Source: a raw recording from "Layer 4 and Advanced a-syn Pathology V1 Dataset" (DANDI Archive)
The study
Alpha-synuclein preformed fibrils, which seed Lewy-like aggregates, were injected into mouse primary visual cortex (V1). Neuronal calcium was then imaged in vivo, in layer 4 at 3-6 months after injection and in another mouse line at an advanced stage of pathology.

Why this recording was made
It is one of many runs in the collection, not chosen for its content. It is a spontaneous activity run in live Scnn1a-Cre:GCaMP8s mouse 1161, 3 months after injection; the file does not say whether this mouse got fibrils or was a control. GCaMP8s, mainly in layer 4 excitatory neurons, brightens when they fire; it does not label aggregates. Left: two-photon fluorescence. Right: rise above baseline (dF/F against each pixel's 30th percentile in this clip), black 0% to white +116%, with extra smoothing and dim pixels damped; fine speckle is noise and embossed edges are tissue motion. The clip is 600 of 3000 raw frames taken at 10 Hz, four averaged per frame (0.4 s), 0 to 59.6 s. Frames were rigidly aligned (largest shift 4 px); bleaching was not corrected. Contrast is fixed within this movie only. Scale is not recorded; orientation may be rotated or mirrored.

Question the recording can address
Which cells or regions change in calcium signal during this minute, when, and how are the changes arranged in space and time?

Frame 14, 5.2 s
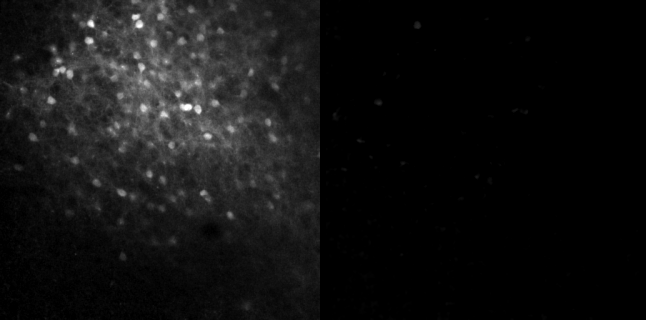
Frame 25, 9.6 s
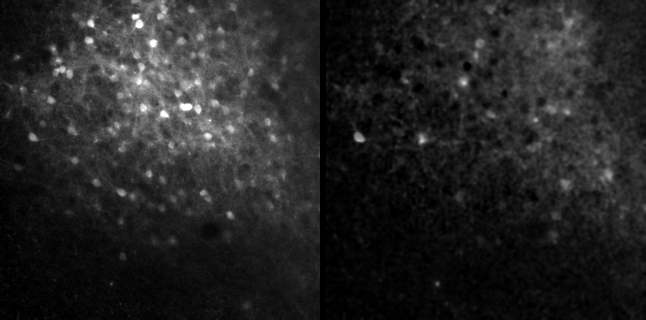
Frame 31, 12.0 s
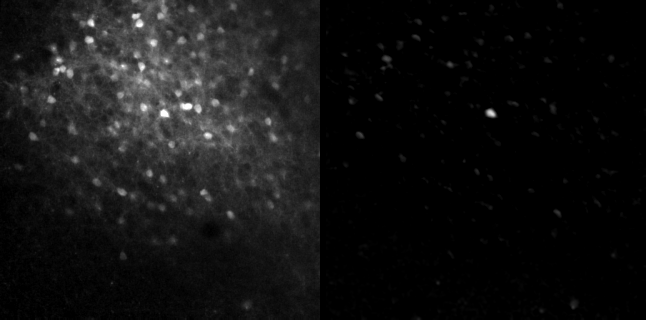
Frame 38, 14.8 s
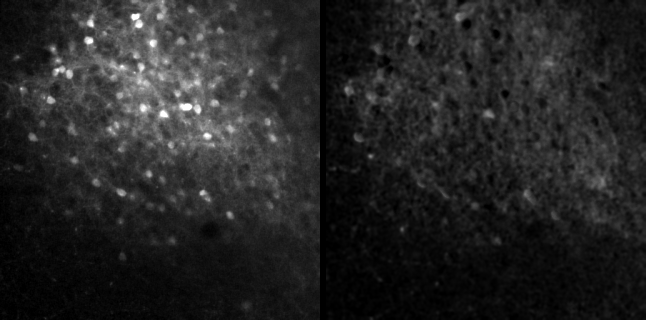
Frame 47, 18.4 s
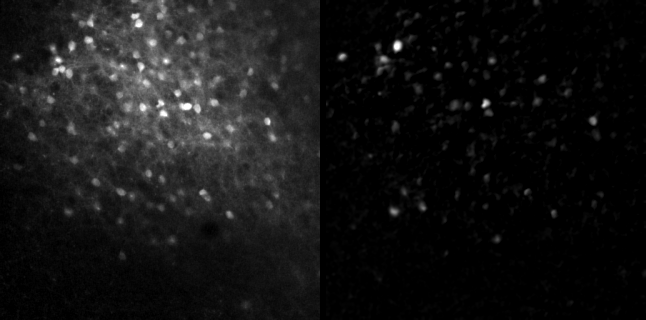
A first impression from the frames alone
Two separate puncta flare together in events 54 s apart. Seen: two compact spots at matching positions are bright at 1.6 s and again at 55.2 s. The right-hand one also appears at 34.0 s and faintly at 56.4-56.8 s, so the pair is not strictly locked. The notes record only one spot recurring. The tissue is steady around 55.2 s, so refocusing is not the obvious cause there. Inference: they may be dendrites of one neuron cut in cross-section, tips of out-of-plane somata, or axonal or swollen neurite segments. Nothing here identifies pathology.

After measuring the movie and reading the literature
Two tiny calcium spots share two large flares
Two very small spots in a mouse's visual cortex really do light up together twice, about 54 seconds apart, but each also lights up alone; they are most simply ordinary pieces of nerve fibre joining shared bursts of activity, and a link to one cell is untested.

What could not be tested comes first: no traced fibre, z-stack, injection status or second view of this field exists here. Focus is not fully excluded, and whether one cell carries both spots is unknown.

Neurites crossing an imaging plane appear as spots much smaller than cell bodies and brighten when the parent cell fires. Two such spots lie on one image row, 57 px apart. The first reader saw them flare together at 1.6 s and 55.2 s; both events (2 of 2) are real. Fitted positions at frames 5 and 139 agree to 0.1 px. The left spot rises from a contrast of 148 to 672 and 529, the right from 33 to 277 and 262, then both fade over about a second.

They are not locked. The right spot flares alone in four events (frames 57, 75, 86, 93) and the left in two (115, 123-125). Outside the joint epochs their correlation is 0.14-0.26.

Against a global-activity account, the pair ranks 16th of 3160 and keeps r 0.67 after removing the field mean and the mean of 78 other puncta. But it was picked for coinciding, the value rests on two epochs, and each spot has better partners (2 and 1). Other spots and somata join in.

Focus: 44 of 52 neighbours stay within 25% in the first event, 42 of 52 in the second and 37 of 52 in both, while the spots rise about 2.8- to 5-fold. However, the two joint events resemble each other in tissue state more than 97% of distant frame pairs, and the left spot's smaller rises also fall in similar states. Frames 26, 38 and 39 are about as similar yet the left spot is near baseline, and the right spot's frame 86 is unlike frame 5. I leave 10% for a focus contribution.

Processing: four raw frames are averaged, so simultaneity is known only to 0.4 s and onset order is lost. The clip is one fifth of the run, so two joint events may misstate the true rate. Rigid alignment leaves depth motion. Display scaling did not create the spots, which show in the left panel, and a masked row test finds no scan-line artefact.

I favour ordinary boutons or cut dendrites with shared drive (65%), then one neuron with unequal events (22%). Similar pairs appear in 1 of 5 other movies. The record does not mention them. PMC12488484 already reports shared plus site-specific transients on single axons; only this example is left as new. Nothing here bears on alpha-synuclein.

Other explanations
1. Two sites on one neuron with local or unequal events: about 22%. FOR: both large joint events; r 0.67-0.71, in the top 0.5% of pairs; boutons on one axon may differ (PMC12488484). AGAINST: four P2-only and two P1-only events; r 0.14-0.26 outside joint epochs; other puncta match each spot better. The deciding test, a traced fibre, cannot be run.
2. Refocus or displacement contributing: about 10%. FOR, and against my reading: in 143 low-skew structures, frames 5 and 139 resemble each other more than 97% of distant frame pairs, and the frames most like 139 include 124, 123 and 115, when P1 also rises. AGAINST: frames 26, 38 and 39 are about as similar to 139 but P1 is 150-173, near baseline; P2's solo frame 86 has state correlation -0.04 with frame 5; most neighbours are stable; residual shift is constant around 137-144. The state measure may also carry activity. No z-stack, so not excluded.
3. Noise, scan-line or display artefact: under 2%. Visible in the unscaled left panel for several frames. Row 162 with the spots masked is 1.9 against 1.2 (SD 2.6), 68th percentile: no row artefact.
4. Fibril-related swollen neurites: unassessable; no injection status or aggregate marker.

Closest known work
Nearest: PMC12488484 (passages opened): boutons on the same corticostriatal axon share most calcium transients yet show bouton-specific ones. Same: small calcium sites with shared plus unique events. Differs: striatum, GCaMP6s, trained movement, and axon continuity was visible; here no fibre links the spots. Left as new: only this one example in layer 4-targeted GCaMP8s tissue, not a new principle.
PMC8918919 (passages opened): calcium of individual thalamic boutons in V1, with out-of-focus subtraction. Differs: LPN axons, visual stimulation.
PMC8643497 (passages opened): fibril-seeded mice show more spontaneous activity and synchrony in layer 2/3 neurons. Differs: neurons not puncta, striatal seeding, somatosensory cortex.
PMC5792425 (passages opened): bouton size in mouse V1 and population coupling of neurons; no bouton calcium pairs in the passages.
PMC8572142, PMC5974322: titles and openings only, not opened.

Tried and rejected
PCA regression of tissue state gave negative cross-validated R2, but with contiguous folds and an activity-contaminated measure; not counted. First row-artefact test was confounded by including the two spots; repeated with them masked. Parent soma: best r 0.64 (P1) and 0.55 (P2), shared with other spots, so none assigned. My first report said other movies repeat the puncta without checking by eye; the check showed many poor candidates, so that claim is narrowed. It also called most neighbours stable without a count; now 37 of 52 in both events. One neighbour, (158,199), rises over 50% in both events (65%, 111%) and correlates 0.64 with P2: possibly a third related spot. No micrometre size was given because scale is unrecorded.

